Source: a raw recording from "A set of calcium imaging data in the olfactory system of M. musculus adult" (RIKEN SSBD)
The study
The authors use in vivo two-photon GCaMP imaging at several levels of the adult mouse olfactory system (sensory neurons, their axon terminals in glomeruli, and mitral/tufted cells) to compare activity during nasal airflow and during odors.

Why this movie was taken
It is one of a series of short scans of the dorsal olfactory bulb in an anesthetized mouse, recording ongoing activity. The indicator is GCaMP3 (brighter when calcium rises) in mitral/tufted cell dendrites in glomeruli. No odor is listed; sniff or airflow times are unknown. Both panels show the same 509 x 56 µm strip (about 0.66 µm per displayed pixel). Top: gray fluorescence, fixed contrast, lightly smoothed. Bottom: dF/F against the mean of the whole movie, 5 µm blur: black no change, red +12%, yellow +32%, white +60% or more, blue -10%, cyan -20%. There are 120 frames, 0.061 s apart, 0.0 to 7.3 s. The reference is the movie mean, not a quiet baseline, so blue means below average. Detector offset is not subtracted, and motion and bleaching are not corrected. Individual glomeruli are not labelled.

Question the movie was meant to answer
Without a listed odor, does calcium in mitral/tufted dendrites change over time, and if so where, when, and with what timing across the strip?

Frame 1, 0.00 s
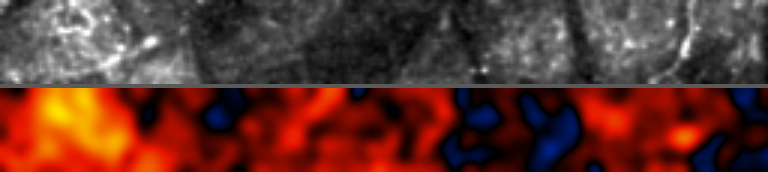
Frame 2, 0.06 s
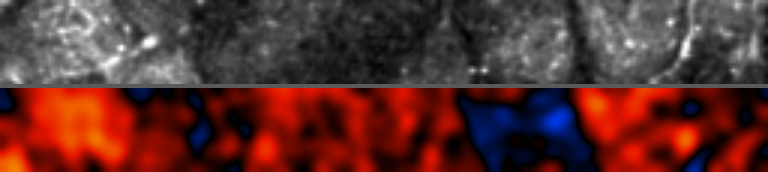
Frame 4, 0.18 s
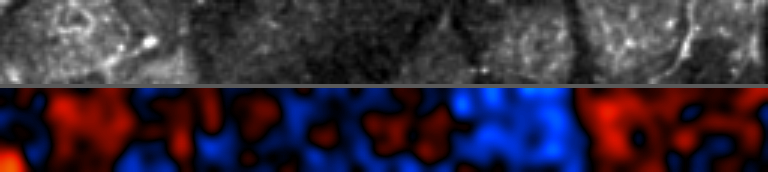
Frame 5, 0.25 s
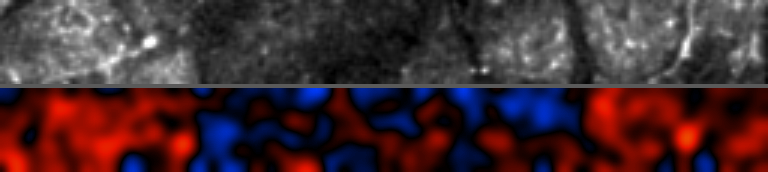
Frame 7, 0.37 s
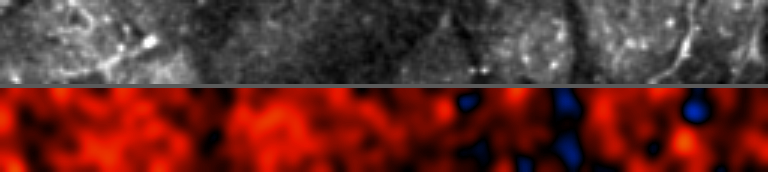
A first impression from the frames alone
Two adjacent glomeruli may trade strength on a slow cycle of about 1.3-1.4 s on top of the fast rhythm. The notes treat the neighbour's slow swells and the granular glomerulus's failed bouts as separate facts, but their times line up. Granular bouts nearly fail at about 2.50, 3.98 and 5.34 s. The neighbour swells at about 2.6, 4.0 and 5.2 s. The two strongest granular bouts (6.07 and 6.44 s, about 15% and 12%) run into the neighbour's lowest state, about 6% below average at 6.63 s. At 2.70 s the opposition is plain: the granular neuropil is deeply below average while the neighbour is raised, with a sharp change at the gap. Known biology: periglomerular and short-axon cells can carry inhibition between glomeruli. Inference: slow mutual suppression, or one slow brain-state cycle acting with opposite sign, gates how strongly each glomerulus answers the shared beat. Both are raised at 1.41 s, so the opposition is not strict, and the pattern was chosen after looking at about five cycles.

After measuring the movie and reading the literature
Neighbouring glomeruli: steady alternation not shown
Two neighbouring olfactory glomeruli in one short recording look opposed for about two seconds, but not before or after, so it is not shown that they regularly take turns, although three weak beats of one do fall on swells of the other.

Dendrites in one glomerulus share input, so each glomerulus can brighten as a unit. The first reader proposed that two glomeruli across a dark gap trade strength every 1.3-1.4 s. The tests this needs first: the decisive ones (a longer recording of the same pair, a breathing or LFP trace, a calcium-insensitive channel, a block of inhibition) cannot be run here. The test that could be run, a negative relation over the record, came out against it.

The events are real. The granular glomerulus follows a 2.7-2.85 Hz beat, with weak crests at 2.52, 3.99 and 5.34 s. The neighbour swells at 2.70, 3.99 and 5.28 s. Each slow signal fills its glomerulus and stops at the border.

The steady alternation is not. Slow components correlate at -0.07 (p=0.44), and crest size over 20 beats is not significantly related to neighbour level (r=-0.19, p=0.42). Opposition holds in 2.2-4.4 s (r=-0.72), not before (0.04) or after (+0.38). The granular slow signal is low at 5 of 7 neighbour swells and high at only 4 of 7 troughs. At 6.13 and near 7.0 s both crest; at 6.63 s, the reader's fourth example, both dip.

Some results favour the reader. The three weakest beats lie on neighbour swells more than chance (p=0.006-0.017), and a narrow 0.6-0.95 Hz band gives r=-0.61 (p=0.043). Both are post hoc: the triple is the reader's own, it weakens when defined by beat amplitude, the strongest beats show nothing, and one of five bands passed. The main test also had only 24% power for half-size coupling. So intermittent suppression remains open, at about 12%.

Could processing have made it? Each pixel is divided by its own movie mean, which cannot set two glomeruli in opposition; the 5 µm blur is far smaller than either. A 7.3 s excerpt with rhythms of 0.68 and 0.82 Hz can: they slide through opposition, and similar stretches arise in 26-32% of surrogates. Local displacement accounts statistically for 32% of the neighbour's slow variance, so some motion is possible.

In three other movies, 0 of 38 near pairs and 1 of 65 pairs 40-130 µm apart were significantly opposed, but this pair is not known to be in them.

The nearest opened paper reports breath-locked mitral/tufted fluorescence and amplitudes varying together across glomeruli (PMC3610170). Nothing new is established. Local bursting or unequal input are possible causes, both untested. The source paper was not found.

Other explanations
1. Slow or intermittent inhibition between these two glomeruli. For: the weakest-beat test (p=0.006-0.017), narrow band r=-0.61 and 2.2-4.4 s r=-0.72. Against: broad-band r=-0.07, all-beat r=-0.19 (p=0.42), strongest beats show nothing, in phase after 6 s. Needs a long recording and an inhibition block; neither is available. About 13%.
2. One slow brain-state cycle of opposite sign. Needs LFP or breathing traces, which do not come with the files. Against: drifting phase; neighbour slow signal against the other six regions r=-0.08 to 0.24. About 6%.
3. Motion or focus. No calcium-insensitive channel exists to test it directly. For: the neighbour's slow signal correlates with its local apparent shift (r=0.55-0.59), and regressing local shifts removes 32% of its slow variance. Against: shifts have sd up to 0.13 displayed px, and the footprint is sharp and glomerulus-shaped. After regression pair r=-0.005, p=0.47. Brightness may bias the registration (inference). About 6%.

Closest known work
Nearest opened: PMC3610170 (passages), mitral/tufted GCaMP2 in anesthetized and awake mice: breath-locked fluorescence in clean air, and trial-to-trial amplitudes that vary together across glomeruli. Same signal type; no slow antiphase between neighbours in the passages read.
PMC3166066 (opened in passages): rat bulb spontaneous activity persists after nerve block, and it cites external tufted bursting and slow mitral bursts in slices. Single units, not glomeruli.
PMC6367436 (opened in passages): strong lateral inhibition scarce, about 5% of surrounding glomeruli on average, up to 20-51% for a small group of neurons. Optogenetic stimulation, not ongoing activity.
PMC3432043 (opened in passages): respiration-related slow membrane oscillations in single M/T cells, likely shaped also by intrinsic components.
PMC7244196 (not opened; abstract opening): synchronous infra-slow ensembles in the accessory bulb.
PMC6565375 (not opened; abstract opening): periglomerular and short-axon cells inhibit each other.
Left as new: nothing established. A slow alternation between neighbouring glomeruli was not found in these, but it is not shown here either.

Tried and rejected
Run: three filters and five band limits, phase-randomised and shift controls, first 0.7 s omitted, all-beat and weakest/strongest-beat tests, lagged correlation, 3.6 and 2.2 s window searches with surrogates, 12 ROI pairings, regression on other regions, global and local registration, injected antiphase, regions in four movies. All results against my reading are listed under observation details. Lagged correlation reaches +0.43 at -0.86 s and +0.32 at +0.86 s, as two near-equal rhythms give; not treated as a finding. A visible positive pair (adjacent dim regions) gave r=0.83, p below 1/2000. Among all region pairs in four movies 7 of 280 were negative at one-sided p below 0.05, with 14 expected by chance.
Not possible here: longer recording of this pair, breathing or LFP trace, second channel, drug block.

